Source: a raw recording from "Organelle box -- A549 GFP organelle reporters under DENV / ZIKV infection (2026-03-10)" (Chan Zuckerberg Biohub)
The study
Live A549 human lung adenocarcinoma cells, each well carrying one GFP-tagged organelle marker (NPM1, H2BC21, ACTB, SLC3A2 or G3BP1), were imaged in 3D every 6 h on a spinning-disk confocal in two uninfected wells, one Dengue-infected well and one Zika-infected well per marker.

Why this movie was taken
It is one uninfected control field (well A4) of the SLC3A2 set, which has 31 uninfected, 16 Dengue and 16 Zika fields, for comparison with infected wells. It was not chosen for what it shows and may be uneventful. Left: GFP-tagged SLC3A2, a plasma-membrane marker, as a maximum projection that may not span the whole cell depth, at gamma 0.7 with fixed contrast; the brightest parts can saturate. Right: label-free phase of the same field, one plane, reconstructed from brightfield. 0.353 µm per pixel. Only 4 frames, at 0, 6, 12 and 18 h after the first; cells can move, divide or detach unseen between them. No virus was added to this well; in infected wells filming began a few hours after virus addition. There is no correction for bleaching, drift or focus. Fields of one well may overlap and are not independent replicates.

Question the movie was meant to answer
Without virus, do cell shape, cell number and coverage, and the distribution or brightness of the SLC3A2 signal change over 18 h, and if so how?

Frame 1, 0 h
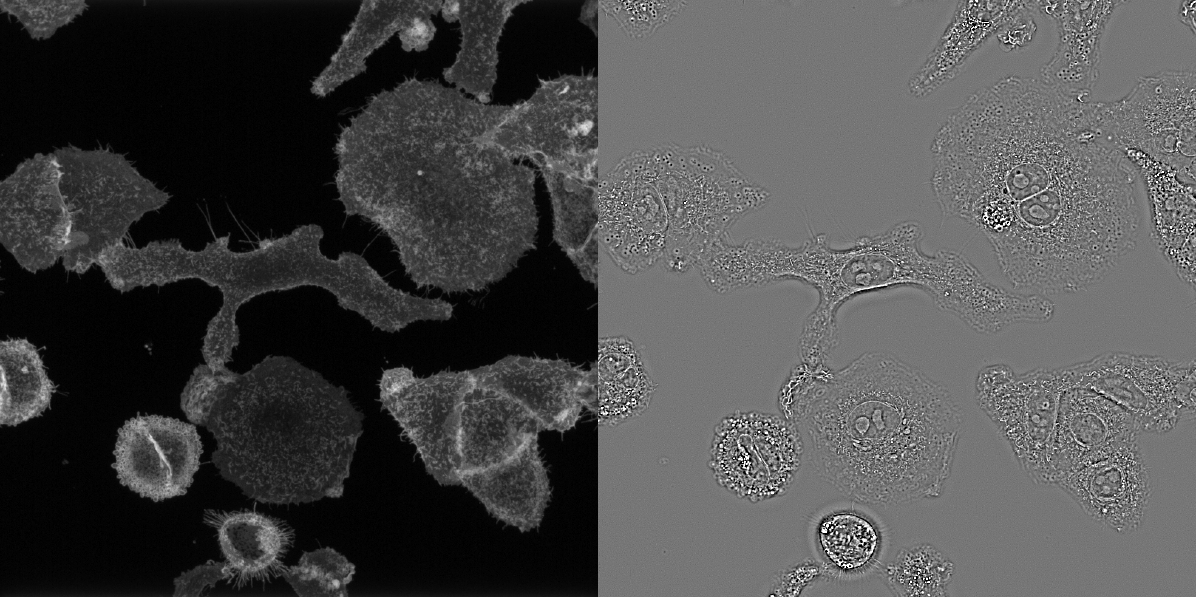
These are A549 lung adenocarcinoma cells, growing at low density and carrying GFP on SLC3A2 (CD98 heavy chain). From other work, this glycoprotein escorts amino acid transporters such as LAT1 to the plasma membrane and binds integrin β tails, linking nutrient uptake to adhesion and growth. Dengue and Zika viruses remodel host membranes and can round or kill cells; this uninfected well shows how much shape, number and surface signal change through ordinary migration and division.

The cells are mostly attached and subconfluent, with wide bare gaps between singles and small clusters. SLC3A2 covers the whole surface: short dashes and specks on flat cells are probably microvilli and small folds, and fine filopodia or retraction fibres fringe the edges. Neighbours share brighter seams, where two membranes meet and stand upright in the projection, so brightness there need not mean more protein per area.

Shapes vary widely, from broad, thin, dimmer cells to a three-armed cell stretched between neighbours. One very large cell holds two adjacent nuclei with no SLC3A2 seam between them, so it is probably binucleate. A compact round pair split by a bright straight seam probably divided recently, and a rounded, spiky, highly refractile cell below it may be in mitosis, though detachment would look similar.

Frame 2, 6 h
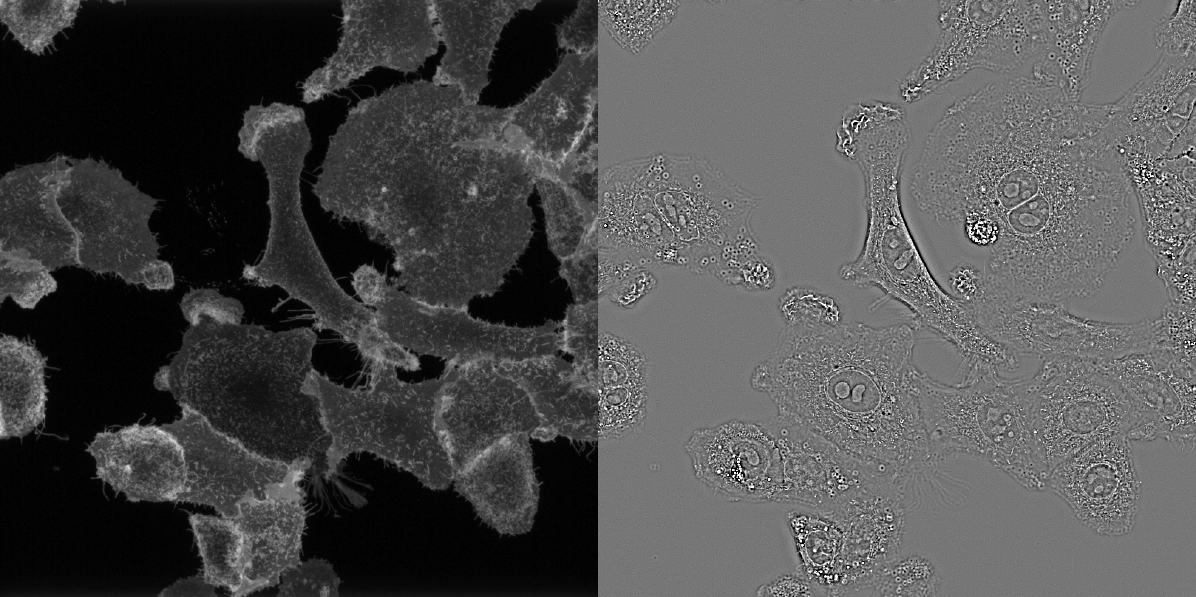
Over these six hours the culture became more connected, mainly through migration and spreading. The three-armed cell has probably repolarised: the likeliest match is now an elongated cell with a broad, ruffled, SLC3A2-bright front and a narrow rear trailing fibres. Specks of SLC3A2 on the bare substrate near its old position are probably membrane torn off as adhesions released. The broad dim cell shifted away from its former edge, where a fan of fine retraction fibres remains, while the neighbouring cluster spread to meet it and closed the gap.

The rounded, refractile cell is gone, and two adherent cells lie near its old position. That fits mitotic exit and respreading, though the lineage is unseen and cells could have migrated in. The compact pair has probably loosened, one partner flattening and dimming as its membrane spread thin. The very large cell still holds two nuclei without a seam, supporting binucleation. SLC3A2 stays at the surface, with no clear overall brightness change.

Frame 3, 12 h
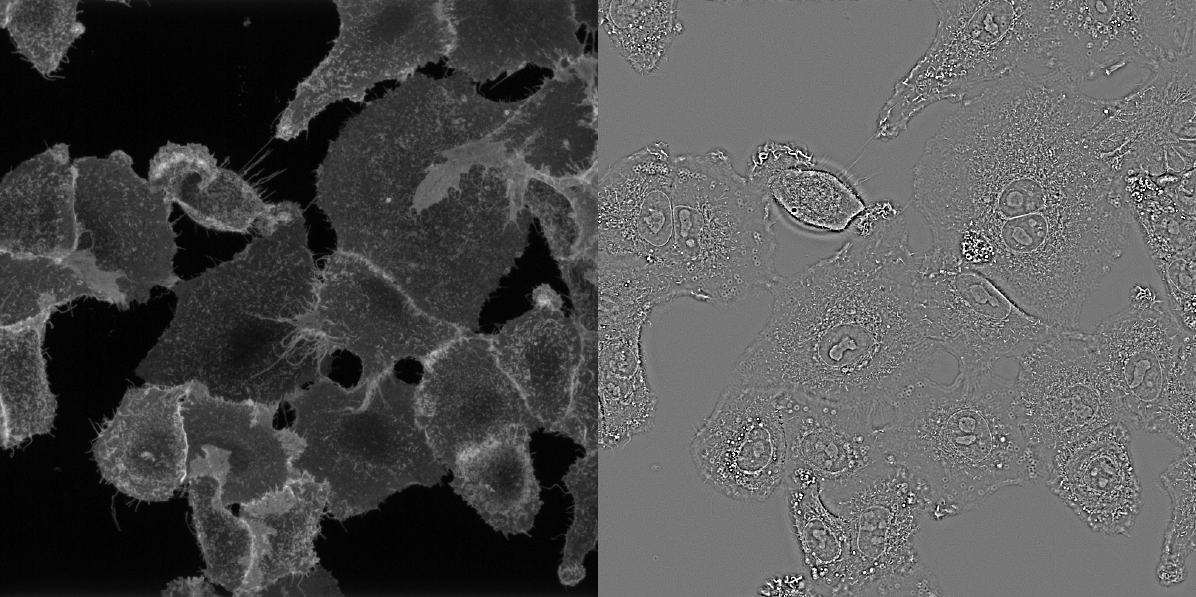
Migration and spreading keep closing the sheet, so cells now cover about two thirds of the field, up from a little over half at 6 h. The elongated cell has probably pulled in its long tail and moved toward the left-hand pair: the likeliest match is a short, thick cell with a curled, ruffled, SLC3A2-rich front, trailing taut retraction fibres on the opposite side. Its polarity and ruffles argue against mitotic rounding. A faint line of SLC3A2 specks lies just beyond where its ruffled front was at 6 h, so it may have advanced further before turning back. The broad dim cell has stretched into the vacated space, probably using the freed substrate, and stays thin and faint.

Neighbours now extend lamellae and curled fibres across this cell's edge. The giant binucleate cell's neighbour, which already overlapped its margin at 0 and 6 h, has pushed that small overlap into a broad, fan-like sheet. These patches are brighter probably because the projection stacks membranes, not because SLC3A2 has increased. Lower in the cluster, only small holes remain between joined cells, while large outer areas stay bare.

SLC3A2 remains at the surface, and its typical brightness over the covered area has not changed. No clear mitotic figure is visible, so growth in connectivity needs no division, though unseen divisions remain possible.

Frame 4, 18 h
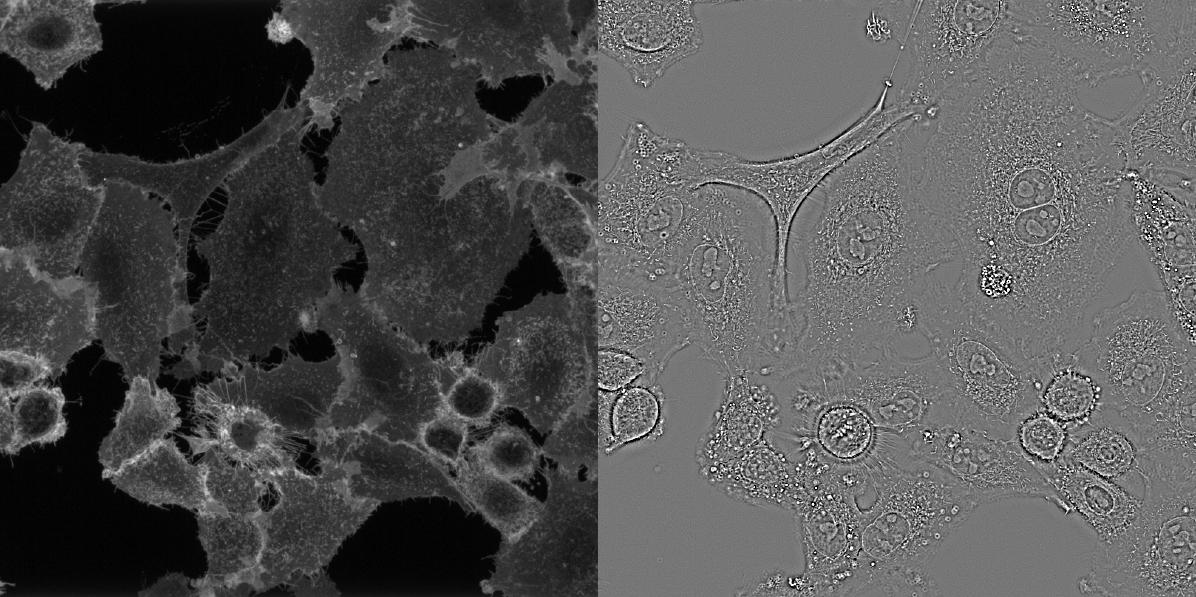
Division is probably again adding cells alongside spreading, and the sheet now covers about three quarters of the field. One cell in the lower cluster has rounded up inside a crown of SLC3A2-bright retraction fibres, with no nuclear outline and a dense clump across its middle that may be chromosomes. This is how a mitotic cell typically stays anchored; early detachment, which can also leave such fibres (PMC10165398), is less likely but possible. In the right-hand cluster, two cells present at 12 h have given way to two close pairs, one rounded and one flatter, so both cells probably divided unseen and their daughters are at different stages of respreading. In the lower cluster, two cells sharing a seam now sit where one lay, another probable division. The rounded pair at the left edge is less certain. Bright rims on the round cells probably reflect folded, upright membrane, and their dark centres may mean the projection misses their tops.

The short, ruffled cell has probably flattened into a thin, three-armed bridge between neighbours. Its concave edges suggest contractile tension, and its dimming to less than half fits membrane spread thin. The broad dim cell has moved into the gap toward this bridge, and a member of the left-hand pair has elongated on the gap's other side.

The giant cell remains binucleate. Over 18 h, connectivity and probably cell number rose, large bare areas persisted, and SLC3A2 stayed at the surface, its brightness within a cell changing with shape.

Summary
Uninfected A549 cells built a more continuous sheet by migrating, spreading and probably dividing, with SLC3A2 (CD98 heavy chain) at the surface throughout. From other work, this protein supports amino acid transport and integrin signalling (PMC10562705). Here its brightness within a cell follows membrane shape: ruffles, contacts, overlaps and rounded cells look bright, spread membrane dim. Cells probably also differ in SLC3A2 amount, because the giant cell, though broader still, is clearly brighter than the broad dim cell.

At 0 h, singles and small clusters left wide gaps. A compact pair and a rounded, refractile cell suggested recent or ongoing division. By 6 h, the three-armed cell had probably become an elongated migrant, the broad dim cell had moved, and adherent cells lay near the rounded cell's old position. By 12 h, more neighbours had met and overlaps had widened, with no clear mitotic figure. At 18 h, the probable migrant formed a thin bridge, one cell was rounded among retraction fibres, and close pairs had replaced single cells, suggesting recent divisions. The giant binucleate cell persisted, neither dividing nor dying in any frame.

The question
The movie answers partly. Shape changes are clear in all frames: cells elongate, ruffle, spread and round. Coverage rises steadily, from about 42% to 55, 66 and 75% at 0, 6, 12 and 18 h; three other uninfected fields, one from this well, also reach about 70 to 75%. Cell number probably rises, from roughly 20 to roughly 30 by eye including cells cut by the edge, but cells can cross the field edges and no separation of daughters was caught. SLC3A2 stays at the surface. Its median brightness over the covered area is steady to 12 h, then about 12% lower at 18 h. The other three fields rise instead, so this small dip is not a general fading of the wells; more thinly spread cells could explain it, but focus and bleaching are uncorrected. Rounded cells occur without virus at 0 and 18 h, and in another uninfected field a close rounded pair is present in all four frames, so rounding alone is evidence neither of infection nor of recent division. One field cannot establish the well's average.

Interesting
First, a granular, refractile body about 11 µm across stays with the binucleate cell in every phase frame, without a matching bright SLC3A2 rim. It starts against the nuclei, lies at the cell's edge at 6 h, and ends about twice as far from the nuclei. It could be an engulfed apoptotic remnant or debris resting on top. I am confident it persists, but not of its identity. 3D imaging with LAMP1 and a membrane-impermeant dye would separate these.

Second, faint SLC3A2 specks lie on bare substrate near places migrating cells probably left, at 6, 12 and 18 h. They could be torn retraction fibres or migrasomes, vesicles that form on such fibres (PMC5674152); I am moderately confident they are cell-derived. Imaging every few minutes with a TSPAN4 marker would test this.

Third, a neighbour overlaps the binucleate cell from 0 h, and by 12 h has widened this into a smooth, fan-like lamella, without the specks seen elsewhere, that persists at 18 h. It may be a microvillus-poor protrusion, suggesting weak contact inhibition of locomotion. The overlap is fairly secure, but which cell lies on top is not. Z-sections, mixed-colour cells and ezrin labelling would resolve it.

